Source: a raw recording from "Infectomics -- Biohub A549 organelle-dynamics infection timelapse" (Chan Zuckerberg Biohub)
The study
The archive films live human A549 lung adenocarcinoma cells carrying fluorescent organelle reporters, with and without flavivirus infection, on a combined label-free and light-sheet microscope. For this marker there are six Zika fields (MOI 5, well A2) and six uninfected control fields (well A1).

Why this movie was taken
It is one of many recordings in a systematic collection on organelle dynamics during infection, not chosen for what it shows. This field received Zika virus, MOI 5. Top panel: fluorescence, green = SEC61B (endoplasmic reticulum), magenta = mCherry viral infection sensor. From general knowledge, not the record, such sensors are anchored in the ER and move into the nucleus once cut by the viral protease. Bottom panel: label-free phase of the same field, one plane. 66 frames, 30 min apart, 3.5 to 36 h after infection (the archive's 'hours post perturbation', taken as the first frame); 0.186 µm per pixel. Fluorescence is a projection that may not span the cells' whole depth, shown with fixed contrast and gamma 0.7; the brightest parts can saturate. Bleaching, drift and focus are uncorrected. Fields of one well may overlap.

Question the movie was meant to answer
Do the ER marker, the sensor signal and the cells' appearance in phase change over this period after Zika virus is added, and if so when and in which cells?

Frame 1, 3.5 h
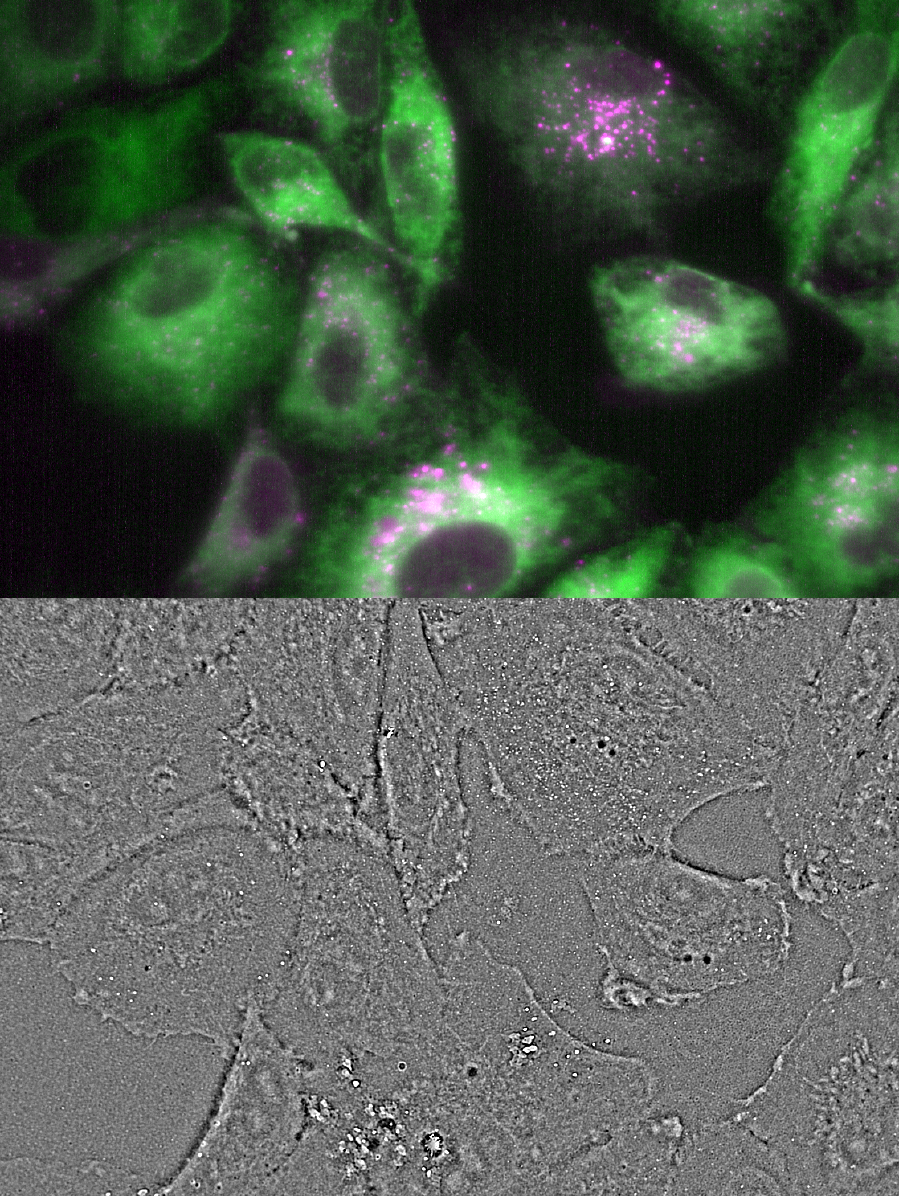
These A549 lung epithelial cells carry SEC61B, a subunit of the ER translocon, so the reporter traces the membrane that Zika virus will need. In flavivirus infection generally, the incoming RNA is translated at the ER, the NS2B-NS3 protease cuts the polyprotein, and viral proteins concentrate ER membrane into replication compartments beside the nucleus (PMC10754076). The mCherry sensor probably sits on the ER until that protease releases it into the nucleus, so nuclear signal would report viral translation and protease activity, not entry itself.

At 3.5 h the cells show no clear sign of that switch. SEC61B forms a continuous perinuclear ER that thins toward the periphery and outlines oval nuclei, which stay dark apart from a faint sensor haze in a few, perhaps baseline leakage or out-of-focus light. Reporter levels differ widely between cells, so each must be judged against its own start. The sensor also collects in cytoplasmic puncta, densest beside the nucleus; these are probably lysosomes or autophagic bodies holding acid-resistant mCherry, and cannot be taken as infection, since uninfected cells of this line carry them too. In phase the cells are flat, spread and attached, with intact borders. The coarse granules over the large bottom cell recur in exactly the same place in an uninfected field, so they are optical and say nothing about vacuoles or lysosomes in that cell.

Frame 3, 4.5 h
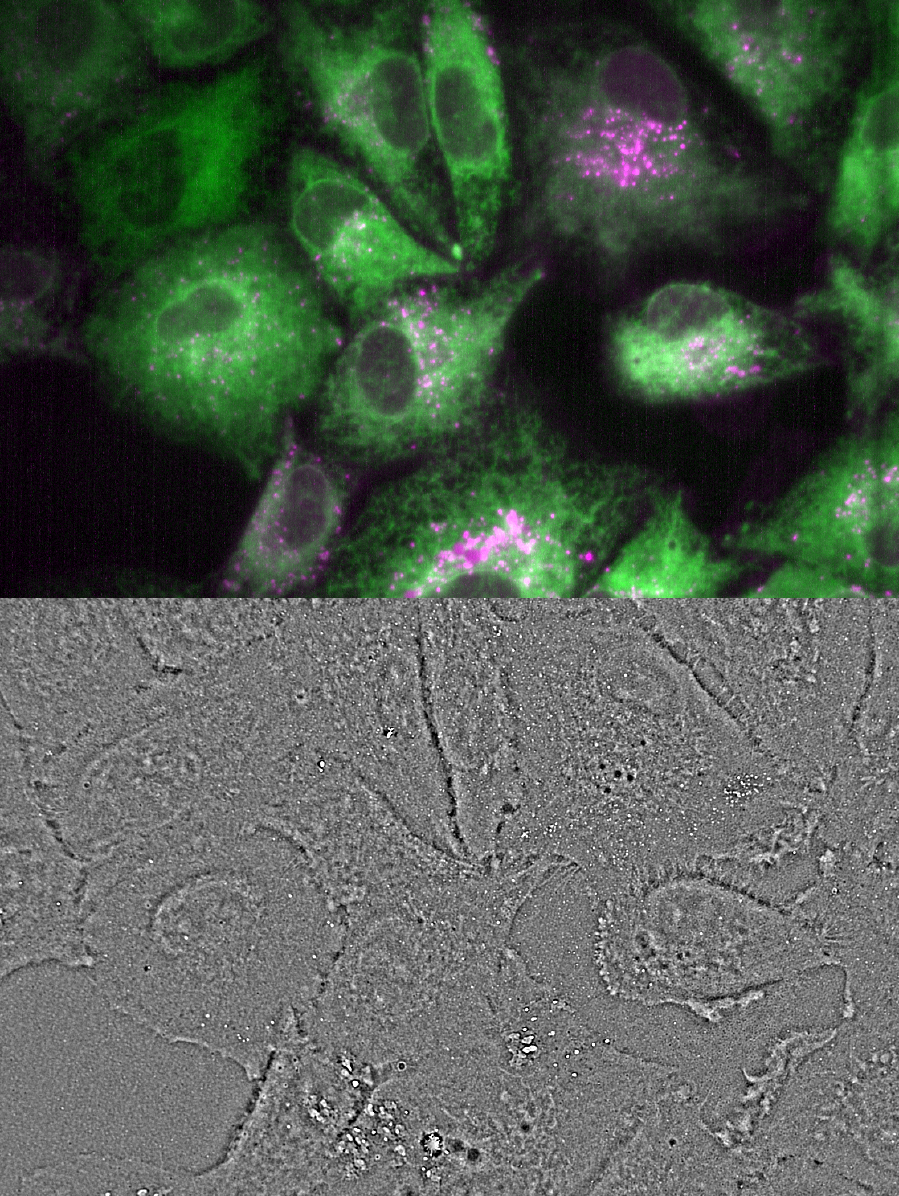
The cells are still migrating and rearranging their contacts, with no convincing sign of viral protease activity. The central cell, rounded at its edge an hour ago, extends a tapered protrusion into the open gap between 4.0 and 4.5 h. Its sensor puncta now sit mainly on that side of the nucleus, fitting motor-driven transport of lysosome-like bodies along microtubules, probably as the cell polarises. The compact cell to its right reshapes too, with ruffled margins and, by 4.5 h, fine spikes in phase that are probably retraction fibres left as its edge withdraws.

SEC61B now resolves nuclear envelopes and a lacy peripheral ER, especially in the large bottom cell; better focus probably explains this, so it is not evidence of ER remodelling. Nuclei remain mostly dark. The weak nuclear sensor haze in the puncta-rich upper cell was already present at 3.5 h, so baseline leakage remains as likely as early cleavage.

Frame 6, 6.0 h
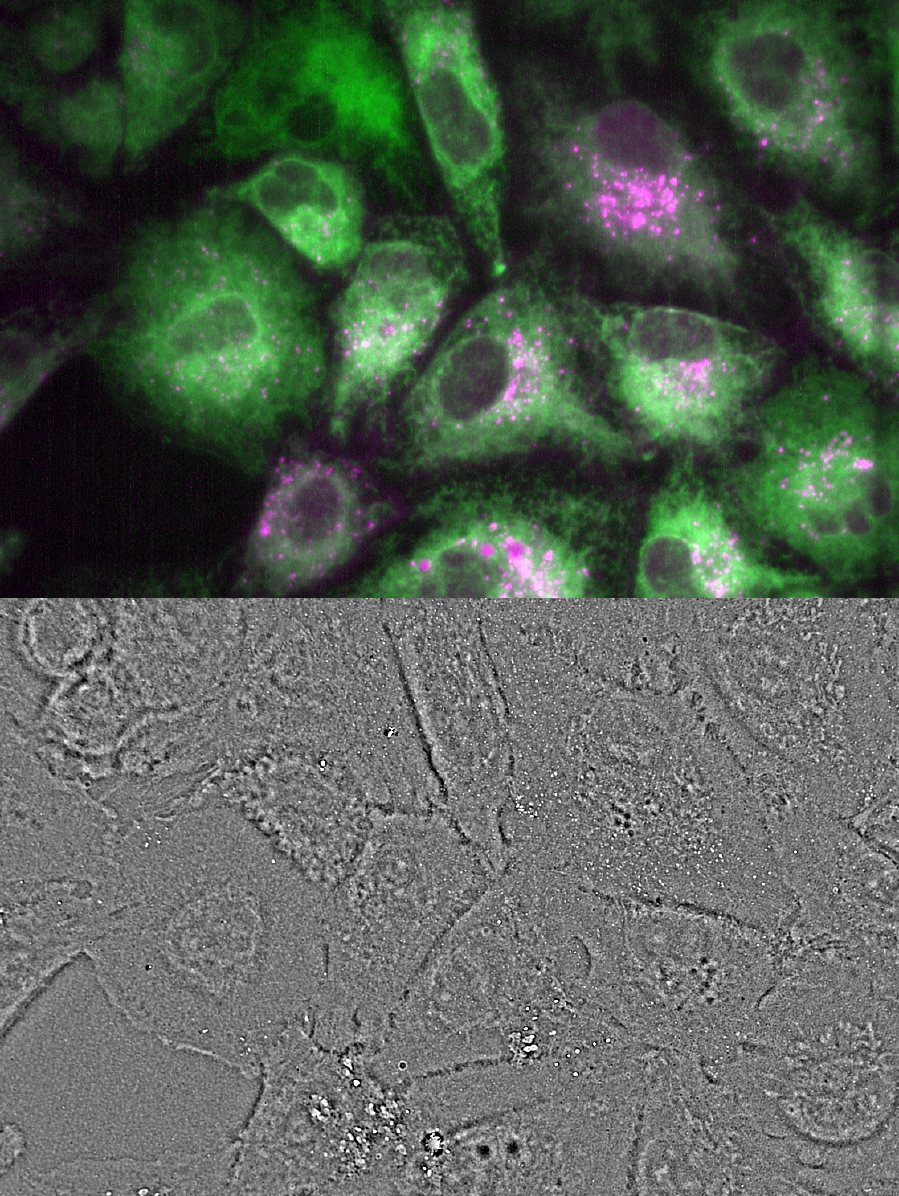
The epithelial cells are closing the gap and exchanging neighbours, still without a convincing protease signal. The central cell broadens its earlier protrusion by 5.0 h, then extends toward the lower right. The compact cell to its right respreads, sending out pointed extensions at 5.5 h, so its earlier edge withdrawal was transient. By 6.0 h the two cells lie side by side, probably through actin-driven protrusion and new adhesions. At upper left, one large rounded cell at 5.5 h is replaced by two smaller rounded bodies at 6.0 h, so a division has probably just taken place.

Above the central cell, one of the paired elongated cells slides down beside it, while its neighbour elongates, trails a thin tail at 5.5 h, then pulls it in and becomes compact. This reversibility fits ordinary motility rather than cytopathic rounding.

The bottom cell now has several larger, rounder sensor bodies, perhaps from lysosomal fusion, though cell movement and focus could contribute. Round SEC61B-poor spaces in the lower-right cell may be vacuoles, but their cause is unclear. Nuclei remain largely dark, and the upper cell's weak nuclear haze has not clearly increased.

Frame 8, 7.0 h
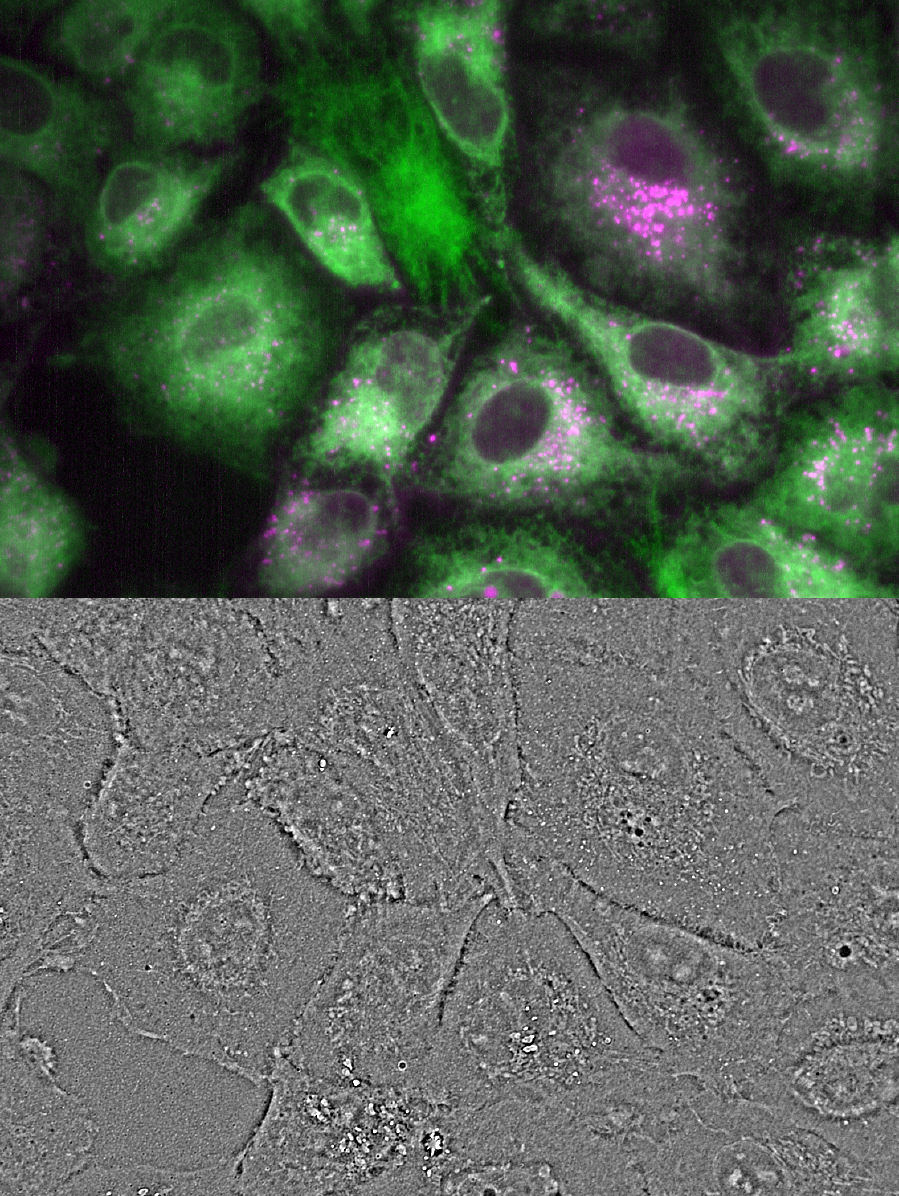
The cells are still trading positions, and crawling explains more of this interval than infection does. The cell right of the central one polarises: by 6.5 h it sends out a narrow arm between its neighbours, and by 7.0 h SEC61B-bearing ER fills it up to the junction where the upper elongated cell's tail ended. That elongated cell draws its body back, leaving its tail thin and faint, so contact sites are being exchanged. Beside it the SEC61B-rich, sensor-poor cell moves in, its ER drawn into streaks at the front, probably along microtubules. At upper left, the two bodies that were rounded in phase at 6.0 h flatten, and one slides out and elongates; they are probably sisters from the division around 6 h.

The upper puncta-rich cell's nucleus looks slightly more tinted with sensor, but several other nuclei look similarly tinted as their SEC61B haze falls, so sharper focus could explain it. The lower-right cell's round spaces are no longer clear, weakening the case for lasting vacuolation.

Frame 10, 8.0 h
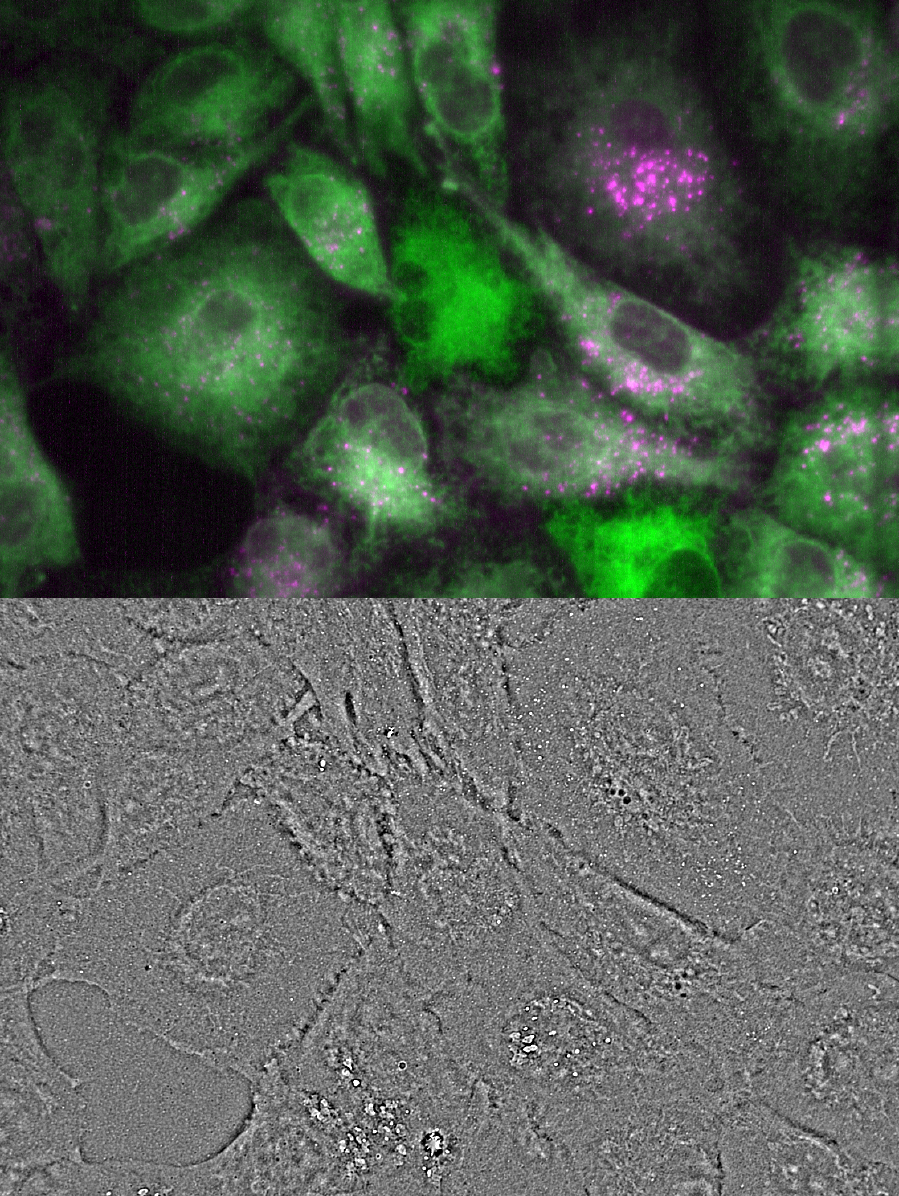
The SEC61B-rich, sensor-poor cell completes its move into the junction, probably pulling its rear free with actomyosin. By 7.5 h its nucleus is resolved on one side of its ER mass, and by 8.0 h the streaked ER has drawn into a compact body. Short, dark strands left behind it in phase are probably retraction fibres. A second SEC61B-rich cell enters from the bottom edge at 7.5 h and shows its nucleus by 8.0 h. Its brightness reflects a newcomer with high expression, not ER induction by virus.

The central cell stretches sideways while its ER veils the nucleus, which could reflect focus or a change in cell height. The polarised cell beside it keeps its long arm.

The sensor still gives no evidence of protease activity: the puncta-rich cell's nucleus looks fainter by 8.0 h mainly because ER haze over it rises and blurs its edge, so its tint cannot be read as a real rise or fall. Its puncta are fewer and more separate, through lysosomal fusion, dispersal or focus. The remaining gap acquires smooth, concave borders, suggesting tensioned actin cables along the bordering cells.

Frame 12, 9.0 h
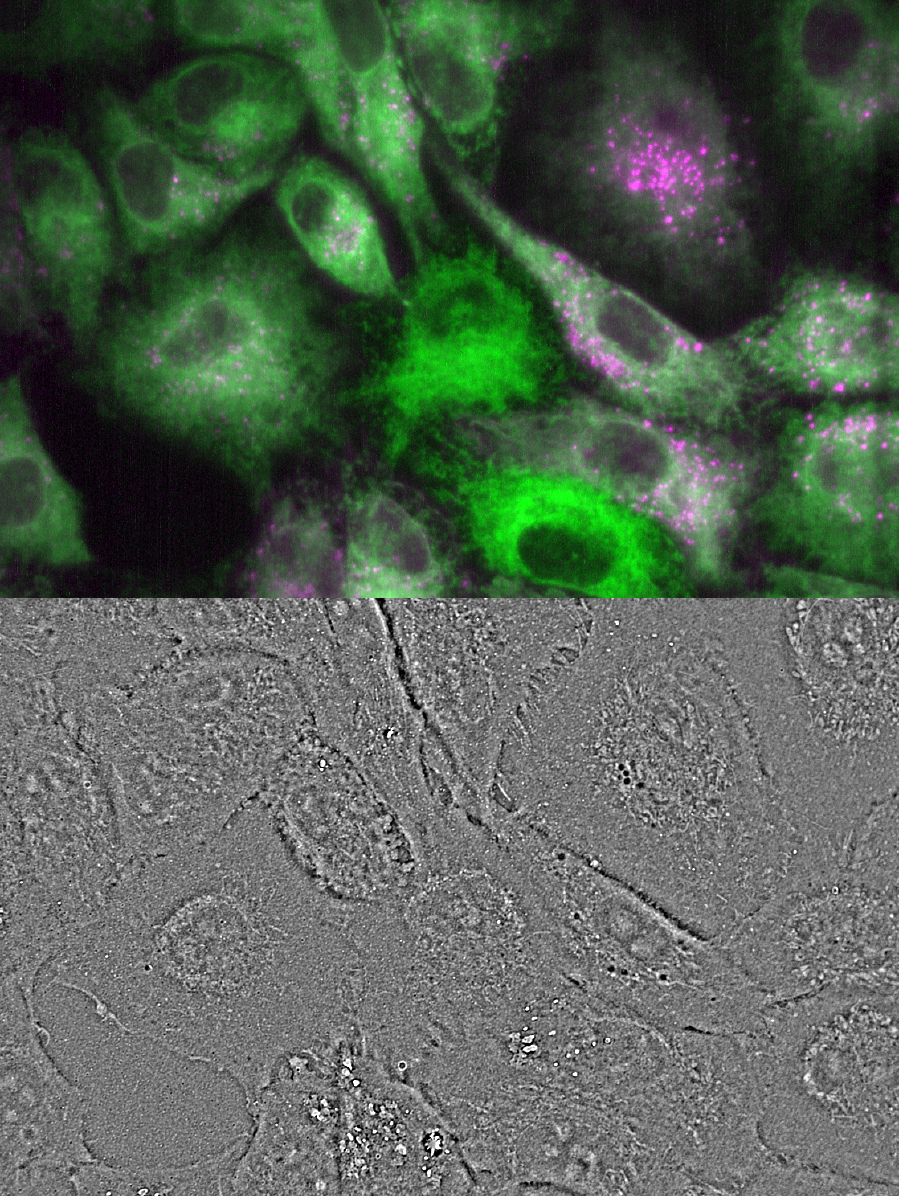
The cells keep sliding past one another, and migration still accounts for the main changes. The SEC61B-rich newcomer moves in from the bottom edge until its whole dark nucleus is ringed by dense ER. The central cell's nucleus shifts away from its thinning, lacy rear, with puncta gathered on the leading side, fitting polarity and microtubule transport. The SEC61B-rich cell at the junction re-spreads, sending ER toward the bottom cells while its nucleus lies at the opposite end, so its earlier compaction was transient.

The ER-capped cell near the gap withdraws toward the bottom edge, about 20 µm in an hour, which is ordinary epithelial crawling speed or a little faster rather than a sign of damage.

The sensor has not clearly entered any nucleus: the central cell's nucleus emerges dark with only the weak tint seen elsewhere. Viral protease activity remains undetected, which does not exclude early infection.

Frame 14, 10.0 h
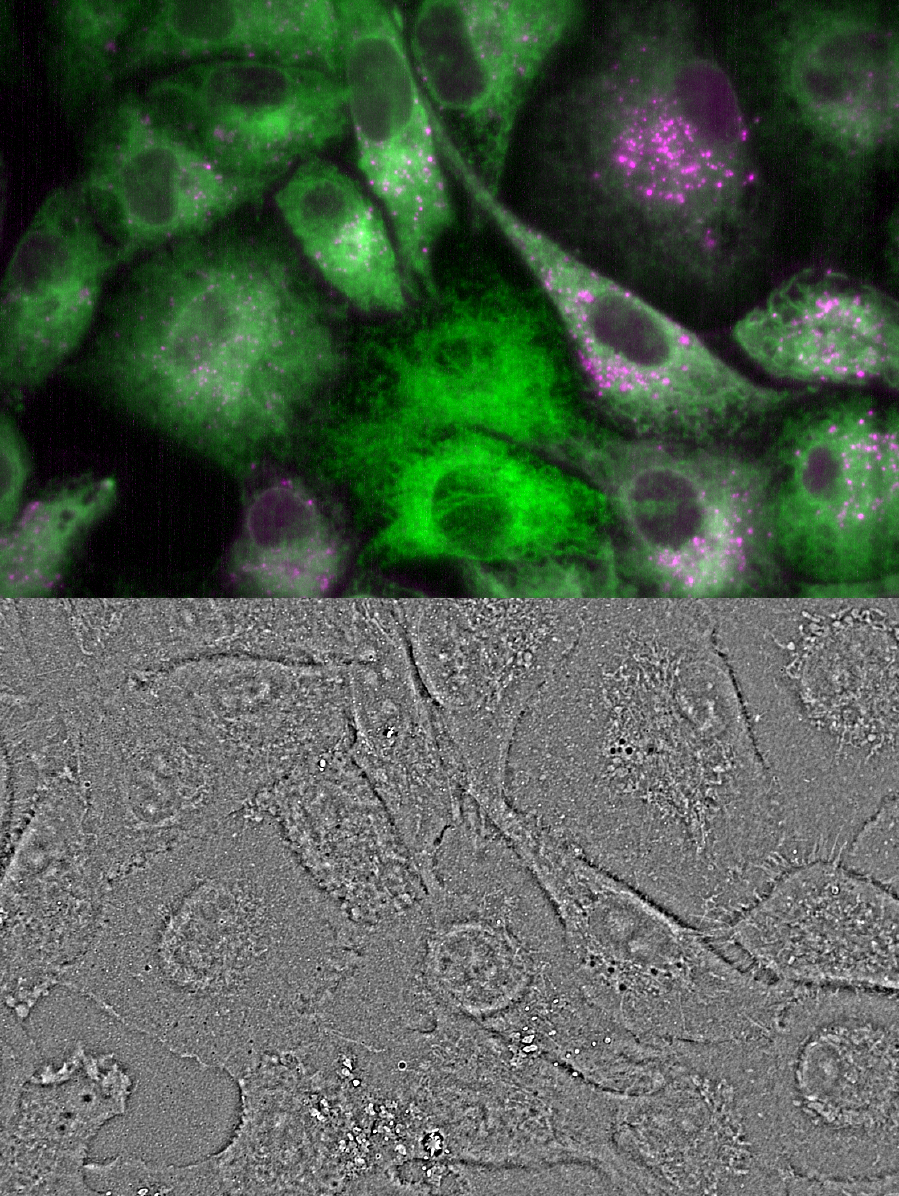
The puncta-rich upper cell now gives the best candidate so far for nuclear sensor, but not yet proof of viral protease activity. Its nucleus emerges beside the puncta cluster by 9.5 h and at 10.0 h is an evenly tinted oval, brighter in sensor than the surrounding thin cytoplasm. Released mCherry would look like this; so would baseline leakage exposed as nucleus and puncta separate. Its tint has risen and faded before, and a lower-left nucleus is also faintly tinted, so persistence is the test.

Migration continues elsewhere. The SEC61B-rich newcomer wedges in under the junction cell, which spreads into a broader lacy ER, while the central cell's nucleus moves aside. SEC61B strands crossing the newcomer's nucleus by 10.0 h could be envelope folds or overlying ER. The right-edge cell draws in after 9.5 h, bundling its ER and leaving retraction fibres. Another cell enters the lower-left gap with a ruffled front, narrowing it by crawling rather than by its tensioned borders alone.

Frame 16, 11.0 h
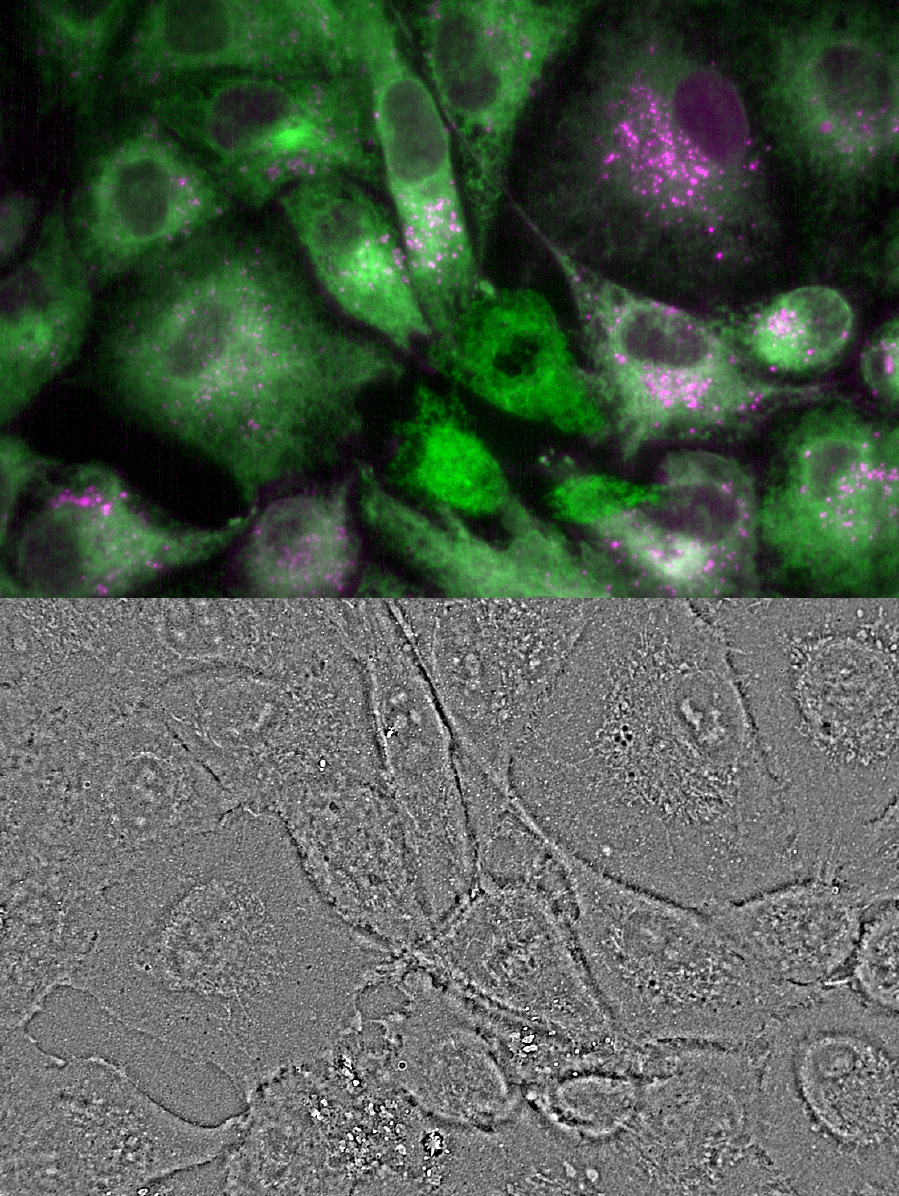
Two cells appear to divide over this interval, so cell-cycle progression now adds to migration. The SEC61B-rich newcomer rounds by 10.5 h, its ER pushed around an irregular dark centre where chromosomes probably lie. By 11.0 h two separate SEC61B-rich bodies have replaced it. The strands crossing its nucleus at 10.0 h may therefore have been prophase envelope folds. The right-edge cell, whose drawing-in I had called migration, was probably rounding for mitosis: two blebbing bodies appear at 10.5 h, and by 11.0 h one has a clear nucleus, its puncta clustered beside it. The junction cell contracts after 10.5 h around a ragged dark centre, perhaps also entering mitosis.

The puncta-rich cell's nucleus holds and slightly deepens its sensor tint through 10.5 and 11.0 h, beyond other nuclei, while the cell stays flat. This persistence strengthens the case for protease-released mCherry and early viral translation; focus or leakage remain possible. SEC61B shows no obvious virus-linked rearrangement there. In the upper-left cell, by contrast, SEC61B gathers into a bright patch about 5 µm across beside a nucleus with hardly any sensor. An early replication compartment or ordinary ER crowding around the centrosome would both fit.

